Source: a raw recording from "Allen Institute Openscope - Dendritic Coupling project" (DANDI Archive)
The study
Awake head-fixed mice, free to run on a wheel, watch Gabor-patch sequences and natural movies while two depths of a visual cortical area are imaged together with a dual-beam two-photon mesoscope. The project asks whether coupling between apical dendrites and cell bodies depends on how well visual input matches predictions.

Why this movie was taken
It is one recording of many, not chosen for what it shows. Female mouse 698808 (Rbp4-Cre;Camk2a-tTA;Ai93, 86 days old), lateromedial visual area, GCaMP6f in layer 5 pyramidal neurons (brighter when calcium rises). Left panel: nominal depth 26 µm, aimed at apical dendrites; right: 338 µm, aimed at cell bodies. Contrast is fixed but set separately per panel; a bright cell can ghost at the same spot in the other panel. Recorded at 9.5 Hz, denoised and motion-corrected, 3 raw frames averaged per frame: 160 frames, 0 to 50.12 s. Scale not recorded. Forward movies: 'flower' 0.7-9.7 s, 'worms' 10.7-19.7, 'flower' 20.7-29.8, 'worms' 30.8-39.8, 'Touch of Evil' 40.8-49.8, with 1 s blanks between. Mean running speed is 0 until about 17.5 s, then intermittent, up to 14 cm/s.

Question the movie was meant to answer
How does calcium activity in the two planes behave during familiar forward movies, and is it related between planes, to the movies or to running?

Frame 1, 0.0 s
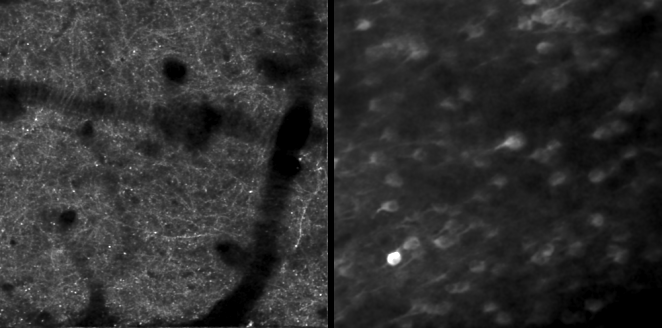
Layer 5 pyramidal neurons of the lateromedial visual area have their cell bodies deep in the cortex and send apical dendrites to branch as tufts in layer 1. Feedforward input arrives largely near the soma, whereas much of the feedback from higher areas lands on the tuft. In other work, backpropagating spikes and dendritic calcium spikes couple the two compartments, and locomotion changes the gain of visual cortex. GCaMP6f reports the calcium that enters with this activity, so the recording can test whether tuft and soma calcium rise together, and whether they follow the movies or running.

The superficial plane holds a dense mesh of thin neurites and bright puncta, probably tuft branches, spines and some labelled axons, interrupted by unlabelled blood vessels. In the deep plane, most somata are dim, several with darker nuclei, as expected of GCaMP-expressing cells at low calcium. Several somata taper into processes pointing the same way, probably apical trunks cut obliquely by the plane.

The mouse is still and the first movie has not begun, so this is a resting baseline. One small soma is far brighter than its neighbours and appears filled, while a mid-field cell with one long taper is moderately bright. One frame cannot separate firing from high indicator expression or chronically raised calcium.

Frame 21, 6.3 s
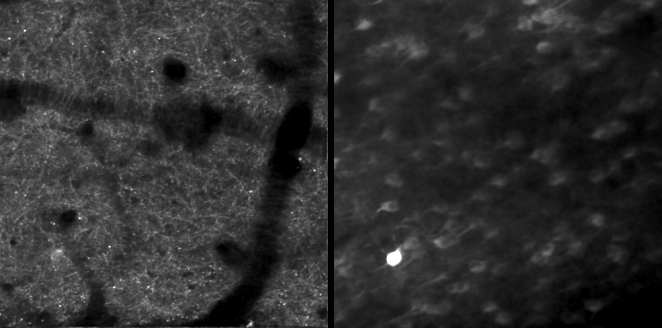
The layer 5 cells fire sparsely and one after another while the mouse sits still and the flower movie plays, with no shared rise around movie onset. The small bright soma settles the earlier doubt: its calcium drops within a second, leaving a dim ring around a dark nucleus until about 4 s, then climbs through 5.4 s to saturate the display from 5.7 s until now. So it was neither permanently filled nor chronically loaded; probably it fires bursts that open voltage-gated calcium channels faster than pumps clear the ion. The mid-field tapering cell dims within about a second, rebounds fully at 1.6 to 1.9 s, then fades, while other somata flash briefly, one at 0.9 s and another from 2.8 to 3.2 s.

In layer 1, short stretches of neurite light up at 0.0, 2.2 and 4.1 s, each in a different place and gone by the next view. They could be tuft branches or axons, and none can be traced to a soma. The new hazy patch in the superficial plane matches the bright soma's position, so it is probably a ghost, not coupling. One presentation cannot separate visual responses from spontaneous firing.

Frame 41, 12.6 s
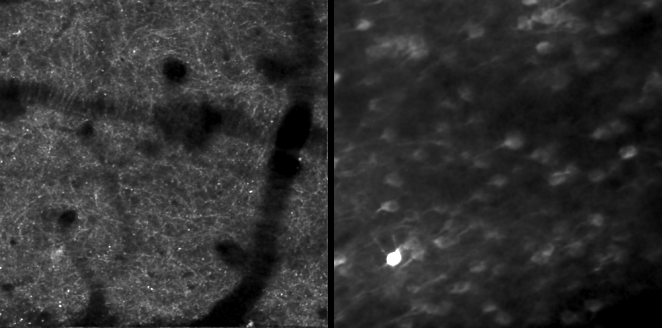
The small bright cell fires in repeated bursts rather than staying active. Its calcium decays from the 6.3 s peak to a ring around a dark nucleus by 8.5 s, rebounds at 9.5 s, falls through 11.7 s, then saturates again at 12.6 s. Fine processes radiating from its soma brighten with the last rise, probably proximal dendrites loaded by backpropagating spikes. The peaks fall late in flower and about 2 s into worms, with no obvious lock to movie onset; an intrinsic bursting tendency or recurrent input could explain them.

Other layer 5 cells still take turns: an upper and a lower soma at 8.5 s, another at 9.5 s, and a different few at 12.6 s. Neither the blank nor worms onset brings a shared change.

In layer 1, scattered puncta and short neurites flicker without a tuft-wide event. The hazy patch fades and returns with the bright soma, strengthening the ghost reading. With the mouse still, running cannot explain these bursts.

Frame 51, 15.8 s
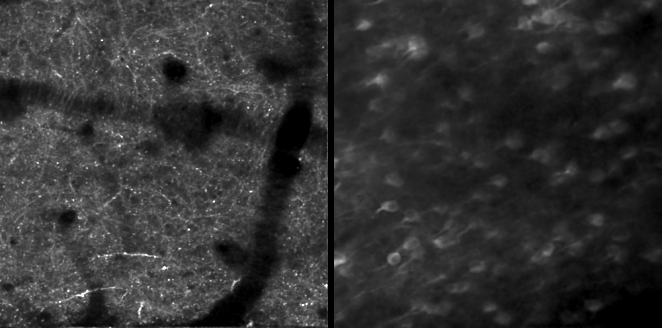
Layer 1 now shows its first multi-branch event: about nine separate stretches of neurite in the lower part of the plane, one of them beside the large vessel, load with calcium together 4 to 5 s into worms. They appear by 15.1 s, peak at 15.4 s and are fading by 15.8 s, when a different group of branches and puncta begins to rise in the upper half. In primary visual cortex the tuft branches of one layer 5 cell usually share their calcium events [PMC6974354], so the first group could be a single tuft invaded by dendritic or backpropagating spikes, though beaded layer 5 axons or several co-driven cells could look the same. The deep plane has no matching filaments, so they are not ghosts.

The somata offer only a loose parallel. A cell beside a small teardrop-shaped soma, near the bursting cell, rises at 14.8 to 15.1 s and fades by 15.8 s, when a few upper somata brighten. None can be linked to the active neurites.

The bursting cell stays quiet, clearing its calcium over about 2 s to a ring around the nucleus without rebound, as the haze above it fades. The mouse has not started running, so locomotion cannot drive the layer 1 event; rising arousal before movement or movie content could.

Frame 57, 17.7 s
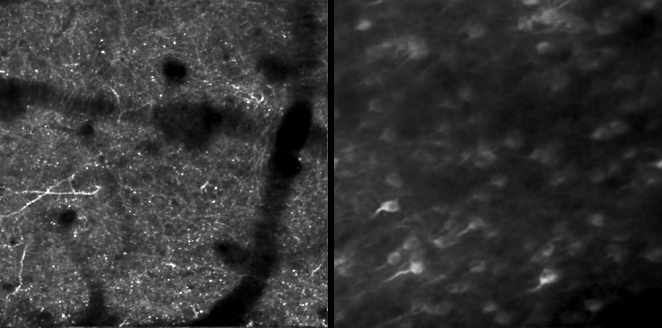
Layer 5 activity picks up in both planes, but as a relay between cells rather than a shared surge. In layer 1, a scattered group of neurites peaks at 16.1 s and largely fades by 16.4 s. Branches beside the large vessel and a long thin process follow by 17.0 s, and are dimming by 17.3 s. At 17.7 s crossing neurites on the far side load together with some twenty shorter stretches scattered across the plane. Each group lasts only about half a second, so this is a series of brief activations in different sets of branches or axons; thin processes probably clear calcium quickly.

Three upper somata peak at 16.1 s, with the scattered layer 1 group. Next, a cell beside the bursting cell loads its soma and tapering process together by 17.0 s, probably as spikes backpropagate into its apical trunk. A lower soma follows from 17.3 s. The teardrop cell rises at 17.7 s, as does a soma cut by the field's margin, in step with the crossing neurites.

Running starts near 17.5 s, so it cannot have triggered the earlier rises, though pre-movement arousal might. The similar timing across planes is suggestive, but no branch can be traced to a soma.

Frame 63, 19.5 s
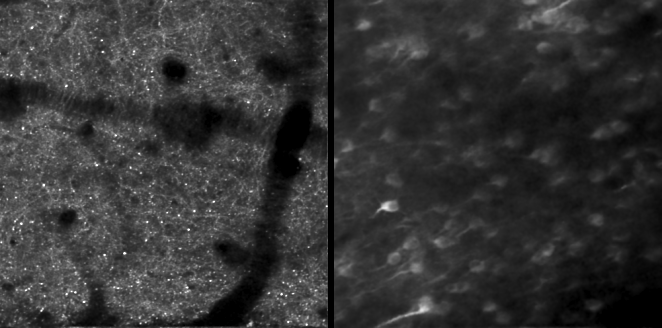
The burst of layer 1 activity ends soon after running begins, while single layer 5 somata go on firing in turn. At 18.0 s the crossing neurites are still loaded and more short stretches light up across the plane. Most are back near baseline by 18.3 s, and a curled branch by the large vessel fades more slowly. The margin soma that began to load with the crossing neurites peaks at 18.0 s and clears by about 18.9 s, so its calcium outlasts theirs; one coincidence cannot establish a link.

The teardrop cell instead saturates at 18.0 to 18.3 s and is still clearing its calcium at 19.5 s, its nucleus darkening as it does. A soma's low surface-to-volume ratio probably slows extrusion, though continued spiking could also prolong the signal. Another soma and its process peak at 18.0 s, and the cell beside the still-quiet bursting cell rebounds at 18.9 s. A bottom-margin soma and its process flare together at 19.5 s, without a comparable layer 1 event.

Running onset therefore brings no sustained rise in either plane, and somatic firing need not come with visible tuft-level activity, although these cells' tufts may lie outside the field.

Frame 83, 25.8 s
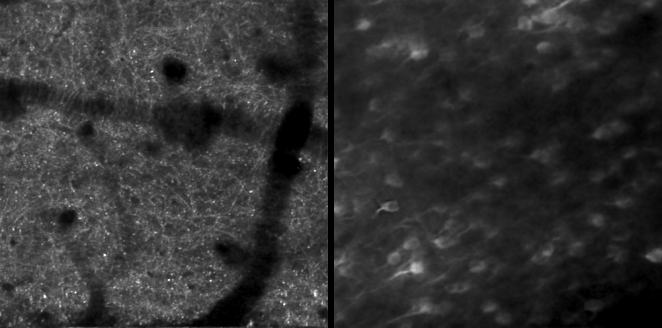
One upper layer 5 soma now enters a prolonged active period built from repeated bursts. It is bright by 20.5 s, around the blank-to-flower transition, dips, saturates from 21.4 to 22.1 s, sags by 23.3 s, then climbs again to near saturation from 23.6 to 24.9 s and falls by 25.8 s. Each renewed rise interrupts a decay, so fresh spiking rather than slow clearance sustains this calcium. The first flower onset brought no comparable activity, which argues against a simple response to movie onset.

Other somata still fire briefly in turn, including one at 21.4 s, an edge cell at 23.6 s, a bottom-margin soma that loads its process near 23.3 s and again from 24.6 s, and the cell beside the bursting cell with its tapering process at 25.8 s.

In layer 1, beaded neurites light up along a long, branching course at 24.9 to 25.2 s and are quiet by 25.8 s, probably one tuft or axon carrying a shared event. A thick process at the deep plane's top margin flares in the same frames but lies elsewhere, so neither is a ghost. It could be an apical trunk serving that tuft or a cell sharing its drive; one coincidence cannot tell. The finer mesh at 25.8 s probably reflects slight tissue movement rather than new activity.

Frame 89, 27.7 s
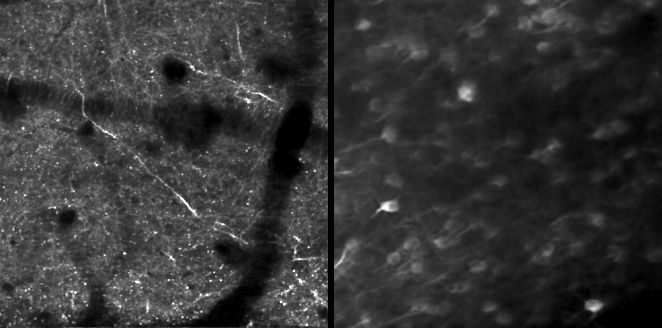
Layer 5 shifts into a clustered episode about 6 to 7 s into flower: several somata load with calcium first, then layer 1 lights up. The teardrop cell starts rising at 26.5 s and saturates by 26.8 s, as a lower soma with short radiating processes jumps from near-dark. An upper soma and its process flare at the same time, and another such pair at 27.1 s. These brief responses are fading by 27.7 s, as a new upper soma flashes.

In layer 1, a few short stretches appear by 27.1 s. By 27.7 s a long, thin neurite and several separate branches are bright, probably tuft dendrites or axons of more than one cell. The deep plane lacks matching filaments, so they are not ghosts.

Backpropagation takes milliseconds, so a lag over half a second suggests shared drive or different cells rather than the same spikes reaching the tufts. The first flower showing had no comparable layer 1 event at this point, favouring internal state or running over movie content alone.

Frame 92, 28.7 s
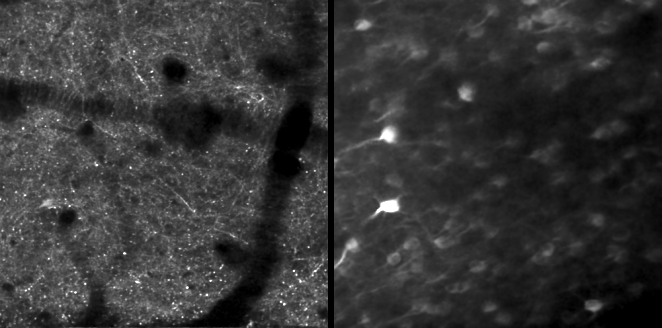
Layer 1 clears its calcium while two neighbouring layer 5 cells fire strongly, so the clustered episode ends at different times in the two planes. The long neurite and other bright branches hold through 28.1 s, then dim sharply by 28.4 s and are faint at 28.7 s.

The teardrop cell reverses its earlier fade: it rebounds at 28.1 s and saturates from 28.4 s, loading its thick taper and several short processes, probably the apical trunk and basal dendrites reached by a new spike burst. The soma above it rises at 28.4 s and saturates at 28.7 s along with a long process. The upper soma that flashed at 27.7 s is clearing its calcium, so this is again a relay.

The new hazy patch in layer 1 matches the teardrop cell's position and is probably its ghost. A small curled branch by the large vessel also lights up from 28.4 s, as a curled branch there did during the teardrop cell's 18 s peak; that coincidence cannot establish a link.

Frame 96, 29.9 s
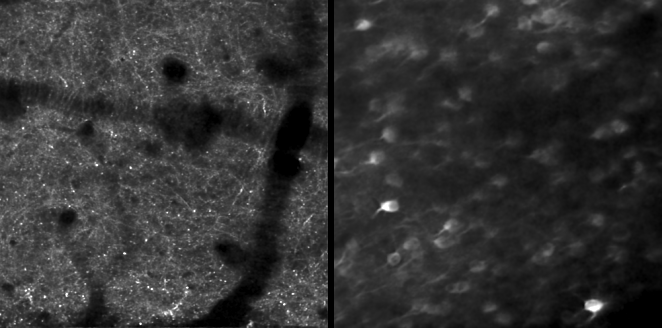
Layer 5 hands activity from the fading pair to new cells as flower ends. The teardrop cell stays saturated to 29.0 s, then its nucleus darkens and its processes dim from 29.3 s, so calcium entry has probably slowed and pumps are clearing it. Its ghost in layer 1 fades too. The soma above decays faster, perhaps after a shorter burst.

Between them, a process brightens at 29.3 to 29.6 s before the soma it seems to join, which is bright only at 29.9 s. Thin processes load quickly, so this need not mean a dendritic spike travelled to the soma. At 29.9 s a lower soma also flashes and an edge cell saturates.

In layer 1, a small cluster flashes at 29.3 s and is gone by 29.6 s. Separate short branches then light up at 29.9 s, alongside the new somata. Flower ends at about 29.8 s, so this could be an offset response, but one coincidence cannot exclude continued spontaneous relay.

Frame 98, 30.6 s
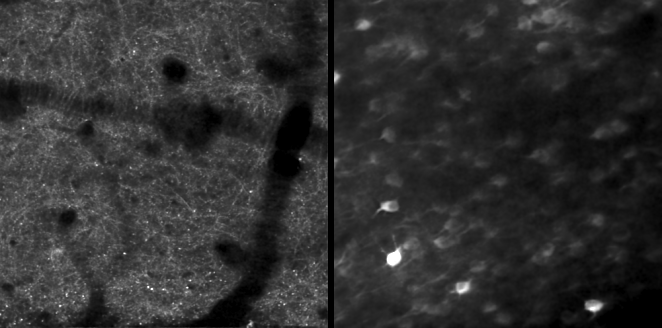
The small bursting cell fires again in the blank between movies, as layer 1 goes quiet. From a dim ring at 29.9 s, its calcium rises moderately by 30.3 s, then saturates the soma by 30.6 s and lights several short processes. This two-step climb suggests spikes adding up in a burst that spreads into the proximal dendrites. A lower soma with a darker nucleus joins it from 30.3 s, and a cell at the field's margin lights up at 30.6 s. The teardrop cell and the other edge cell are clearing their calcium, and the pair between them fades further, so the relay continues.

In layer 1, the short branches seen at 29.9 s are mostly gone by 30.3 s and the mesh is dimmer by 30.6 s, so that activation was brief. The faint haze there matches the bursting cell's position, probably another ghost rather than its tuft.

The burst starts within about half a second of flower's end, but this cell also peaked mid-movie, so it is not simply an offset response.

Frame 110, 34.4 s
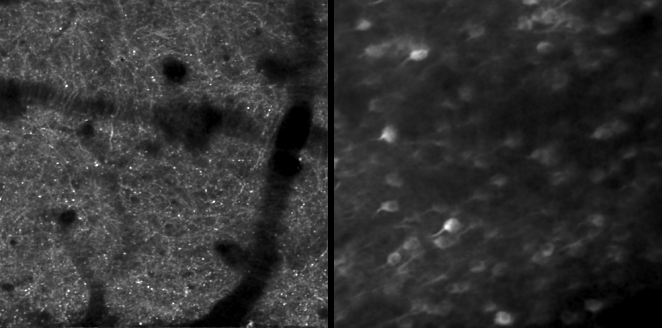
Layer 5 falls quiet in the first seconds of worms, then a new set of cells takes over. The bursting cell does not rebound: its fine processes dim by 31.2 s while the soma is still saturated, and the soma fades to a ring around the nucleus by 33.1 s, as expected if thin dendrites clear calcium faster than the larger soma. The teardrop cell and lower soma fade too, and a margin cell flashes briefly at 31.8 s.

From 33.7 s a soma and its tapering process brighten together, probably as spikes invade a proximal dendrite, and peak at 34.0 s. The soma above the teardrop cell and a bottom-margin soma flash in that same view. By 34.4 s the tapering cell is already dimming, and an upper soma is rising in its place.

In layer 1, a few neurites light up only around 32.5 s. Many puncta and one short neurite stand out at 34.4 s, perhaps active spines or boutons, though a slight focus shift could also sharpen puncta. The somatic flashes at 34.0 s therefore come before any multi-branch event.

About 2 s into the first worms the bursting cell was saturated; now it is decaying, which weakens a movie-locked explanation.

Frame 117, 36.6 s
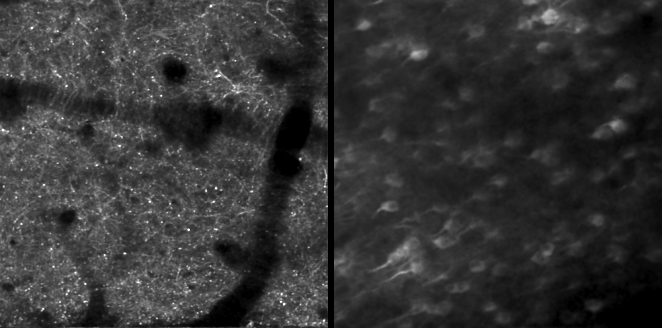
Layer 1 produces another multi-branch event about 4 s into worms, while layer 5 somata keep handing over activity. Several well-separated neurites load by 34.7 s, including the short one visible at 34.4 s, which therefore marked the event's start rather than a focus change. More long branches join at 35.0 s; at 35.3 s the first group has dimmed while about half the active neurites are still bright, and nearly all are dark by 35.9 s. This staggering suggests several tufts or axons sharing drive, not one cell.

Below, an upper soma and its taper saturate from 34.7 to 35.3 s and then clear slowly, while its neighbour only flashes and the bottom-margin soma fades. A pair toward one side rises by 36.3 s, then clustered cells load their processes by 36.6 s, alongside a second layer 1 group that includes a small branching patch. No link is traceable.

The first worms showing also had layer 1 activity 4 to 5 s in, but other neurites carried it: the group that peaked at 15.4 s stays dark here. At 36.3 to 36.6 s, however, roughly a third of the area active at 16.1 to 16.4 s lights again, at almost the same moment of the movie. Movie content gains some support from this partial repeat, though two presentations cannot exclude chance or arousal.

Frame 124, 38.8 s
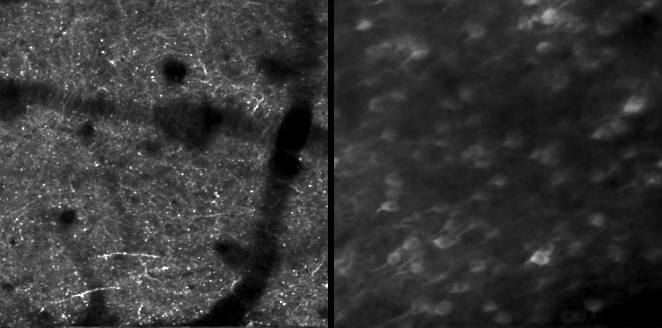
Layer 1 repeats two of its earlier activations late in worms, so fixed groups of branches fire together again. An upper soma saturates at 36.9 to 37.2 s, with one of the clustered cells and its long taper, as a mid-field soma flashes. As they fade, crossing neurites rise from 37.5 s, peak at 37.8 s and drop by 38.1 s. They are the same neurites, with many of the same scattered shorter stretches, that lit up at 17.7 s, and both events fall 7.0 s into worms. The margin soma that loaded with them then does so again, peaking at 37.8 to 38.1 s after staying dark in between. It may belong to this arbour or share its drive; no path can be traced.

The near-parallel neurites bright from 38.5 s are the group that peaked at 15.4 s, including the stretch beside the large vessel. They fired 4.7 s into the first worms but 7.7 s into this one, before the crossing group then and after it now, so a movie scene cannot alone set their timing. The mouse was still the first time and is running now, so running is not required either. Such reproducible groups fit single tufts or axon arbours.

The curled branch by the large vessel also lights at 37.5 and 38.8 s while the teardrop cell is quiet, which weakens that suspected link. A lower soma and one above the side pair brighten by 38.8 s.

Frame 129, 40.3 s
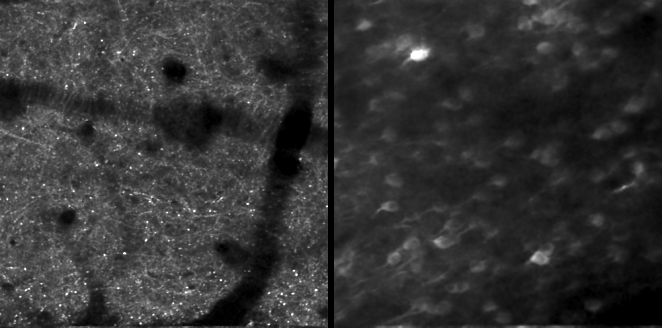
Layer 1 finishes its run of brief activations as worms ends, and layer 5 firing passes to new cells in the blank. The near-parallel neurites are almost dark by 39.1 s, when another group of about twenty stretches flashes, the brightest beside the large vessel, by a smaller vessel and mid-field. These fade at 39.4 s and are gone by 39.7 s. In primary visual cortex only about 3% of tuft calcium events stay within one branch [PMC6974354], so each scattered group is more likely the arbour of one or a few cells than a set of independent branches.

Below, the lower soma climbs to a peak at 39.4 to 39.7 s, as layer 1 falls quiet, then clears slowly. The planes again follow different courses.

By 40.0 s, just after worms ends, an upper soma starts to rise, saturating by 40.3 s with a short process, and a process near the side margin lights up. A long, straight neurite and a few mid-field branches brighten in layer 1 at 40.0 s and are already dimmer at 40.3 s. Activity in both planes also followed flower's end at 29.9 s, but layer 1 stayed nearly silent after the first flower and first worms ended. An offset response is therefore inconsistent at best; chance or running could explain it.

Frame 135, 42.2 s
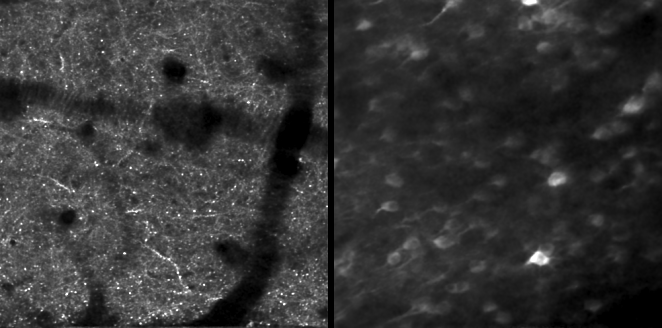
Both planes start quietly as Touch of Evil begins, then layer 5 activity gathers about 1 to 1.5 s into the movie. The upper soma clears most of its calcium by 41.6 s, and the nearby margin process fades faster, so the activity that followed worms was brief.

In layer 1, a few short stretches begin to load by 40.7 s and peak at 41.0 s, around movie onset, and a long neurite replaces them at 41.6 s before going dark. Most of those short stretches had also been active at 27.7 s, late in flower. An onset response is therefore unlikely: the stretches start rising at or before onset, re-fire from another movie, and the somata show no matching rise.

Below, the lower soma had been clearing its calcium, then reverses from 41.6 s and saturates by 42.2 s, probably with a new spike burst. A side soma and a top-margin process follow at 41.9 s, then a mid-field soma and a top-margin soma at 42.2 s. Several separated layer 1 neurites load only in this last view. That order, somata before layer 1, resembles 26.5 to 27.7 s and again suggests shared drive, though none of these neurites can be traced to a soma.

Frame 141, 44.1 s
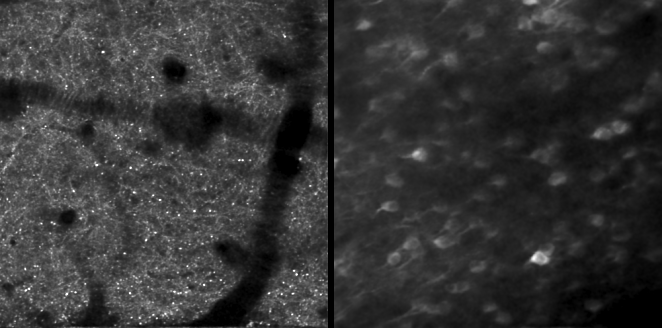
The shared rise early in Touch of Evil breaks up, with layer 1 falling quiet first while layer 5 somata clear their calcium slowly and then pass activity on. The scattered neurites hold through 42.6 s, drop sharply by 42.9 s, leaving only a short remnant, and are mostly dark by 43.2 s. The mid-field and top-margin somata peak around 42.6 s and fade over the next second, as does the side soma. The lower soma stays bright longer, and its nucleus appears as a darker centre as it clears, so its burst was probably larger or longer. Slow clearance from somata could account for much of this mismatch between planes.

It cannot account for the next rises: one of a neighbouring side pair brightens at 43.8 s and its partner by 44.1 s, when a soma across the field flashes with its process and an upper soma brightens. Layer 1 offers only a faint patch near the large vessel at 43.8 s, gone by 44.1 s. Somatic activity again proceeds without a visible multi-branch event, though these cells' tufts may lie elsewhere.

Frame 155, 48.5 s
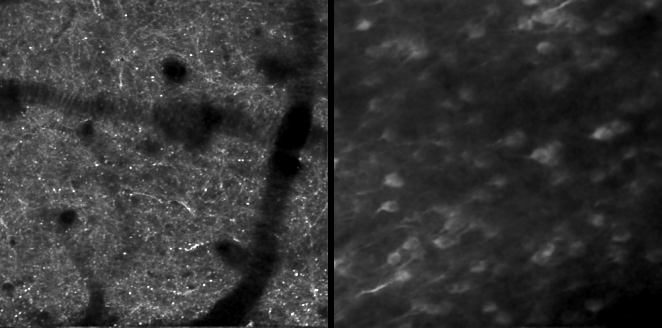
Both planes sink into a lull mid-way through Touch of Evil, then layer 1 re-enters a multi-branch episode made partly of groups seen before. The soma that flashed with its process at 44.1 s is nearly dark by 45.7 s. The lower soma clears its calcium slowly, whereas one of the side pair peaks near 44.8 s before clearing. A mid-field soma flashes around 46.0 s, and another soma peaks with its taper at 47.0 s; its process is dark by 47.9 s but the soma is still raised, again fitting faster clearance from thin dendrites. No multi-branch event accompanies it.

At 47.9 s, part of the beaded layer 1 group of 24.9 s lights again, together with the same top-margin deep process that flared with it then. The positions differ between planes, so this is not a ghost. Two matched events make the process a candidate trunk for that tuft, although shared drive would look the same and no path is traceable. By 48.5 s other stretches replace them, including a long mid-field neurite and several last seen together at 17.0 s, while a lower soma loads its long process.

Layer 1 was also active about 7 s into both worms showings and the second flower, but the crossing group common to worms is absent here. So its recurrence in worms may still reflect content, while layer 1 activity at this time in general does not.

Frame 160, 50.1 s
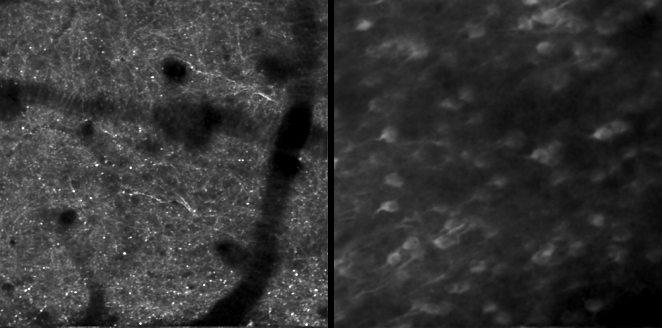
Layer 5 ends the recording as it has behaved throughout: a brief lull, then new activity in both planes around movie offset. The lower soma's long process clears by 48.9 s and the soma largely by 49.2 s, while a mid-field soma flashes only at 48.9 s. Layer 1 loses most bright branches by 48.9 s and stays quiet through 49.5 s. A process among the clustered cells loads at 49.8 s, and the tapering soma above the teardrop cell rises at 50.1 s.

By then, a long neurite between two vessels is bright in layer 1, the same one that fired in the 27.7 s event. The mid-field neurite active at 48.5 s appears to fire again, now with a fork, so the same branches can reactivate within two seconds and can join different groups. This follows the end of Touch of Evil by about 0.3 s, as activity followed the second flower at 29.9 s and the second worms at 40.0 s. However, the first two movie ends brought almost nothing in layer 1, few cells join in, and different ones each time, so an offset response stays weak.

Overall the planes are loosely related. Two deep elements each fired twice in step with a fixed layer 1 group, which is suggestive of coupling, but no tuft can be traced to its soma, and the role of running or arousal remains unresolved.

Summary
Layer 5 pyramidal neurons receive much of their feedforward drive near the soma and feedback on layer 1 tufts. GCaMP6f reports calcium entering with spikes and dendritic events. Here the cells fired sparsely and in relay. While the mouse sat still, one small cell burst repeatedly (bright at 0, 6.3, 9.5 and 12.6 s), clearing to a ring around its nucleus between bursts. Layer 1 flickered locally until successive groups of neurites loaded from 15.1 to 18.0 s, before and around running onset, and were mostly quiet by 18.3 s. Somata kept taking turns: the teardrop cell at 18 s, an upper cell in repeated bursts from 20.5 to 24.9 s, and a cluster at 26.5 to 28.7 s, with layer 1 peaking at 27.7 s. Further brief multi-branch layer 1 events came at 24.9 to 25.2, 34.7 to 35.3, 36.3 to 36.6, 37.5 to 39.1, 40.0, 42.2 and 47.9 to 48.5 s. Several re-used earlier groups of branches. Both planes ended with a few new activations at 50.1 s.

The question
The movie answers this partly. Both planes show sparse, brief activity, and some episodes overlap (16.1 to 18.0, 26.5 to 27.7, 42.2 s). Others do not: somata fire without visible layer 1 events at 19.5 and 44.1 s. Two deep elements did follow fixed layer 1 groups: a margin soma with the crossing neurites (17.7 to 18.0 and 37.8 s), and a top-margin process with a beaded group (24.9 and 47.9 s). These are candidate soma-tuft pairs, not traced ones.

For the movies, the crossing group fired 7.0 s into both worms showings, and part of another repeated about 5.5 s in. The near-parallel group, however, fired 4.7 s and then 7.7 s in, and others repeated across different movies. Activity near three of five movie ends is too inconsistent to call a response. Running onset brought no sustained rise. Layer 1 was more active after 15 s, but that began before running, and from then on it did not track the 2.5 s mean speed. Another recording from this mouse also has multi-branch layer 1 events at zero speed. In primary visual cortex, running and visual stimulation raise activity without changing soma-tuft coupling [PMC6974354].

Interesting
First, all of the small bursting cell's bursts, including the one at 30.6 s, fell in periods of zero mean speed. A cell at the matching site in two later recordings from this mouse also burst only in such periods. This could mark a cell favoured by stillness, but it was also silent from about 14 to 17 s while the mouse was still. I am confident of the bursts, not of their cause. Longer recordings with pupil and frame-by-frame speed, then patch recording, would test it.

Second, thin processes dimmed before their somata (31.2 to 33.1, 47.0 to 47.9 s). Higher surface-to-volume ratio probably speeds clearance, which could by itself make the planes appear uncoupled. I am fairly confident of the pattern, though display saturation hides somatic peaks. Deconvolved traces and faster imaging of connected compartments would test it.

Third, layer 1 events re-used fixed groups of scattered stretches: those at 15.4 s again at 38.5 s, and those at 17.7 s again at 37.8 s. Groups whose members rise together twice look like single tufts, whose branches usually act together [PMC6974354], or like axon arbours or tightly co-driven cells. I am confident of the repeats and unsure of the source. Sparse labelling, volumetric tracing to the two candidate deep partners and a soma-restricted indicator as control would separate these.

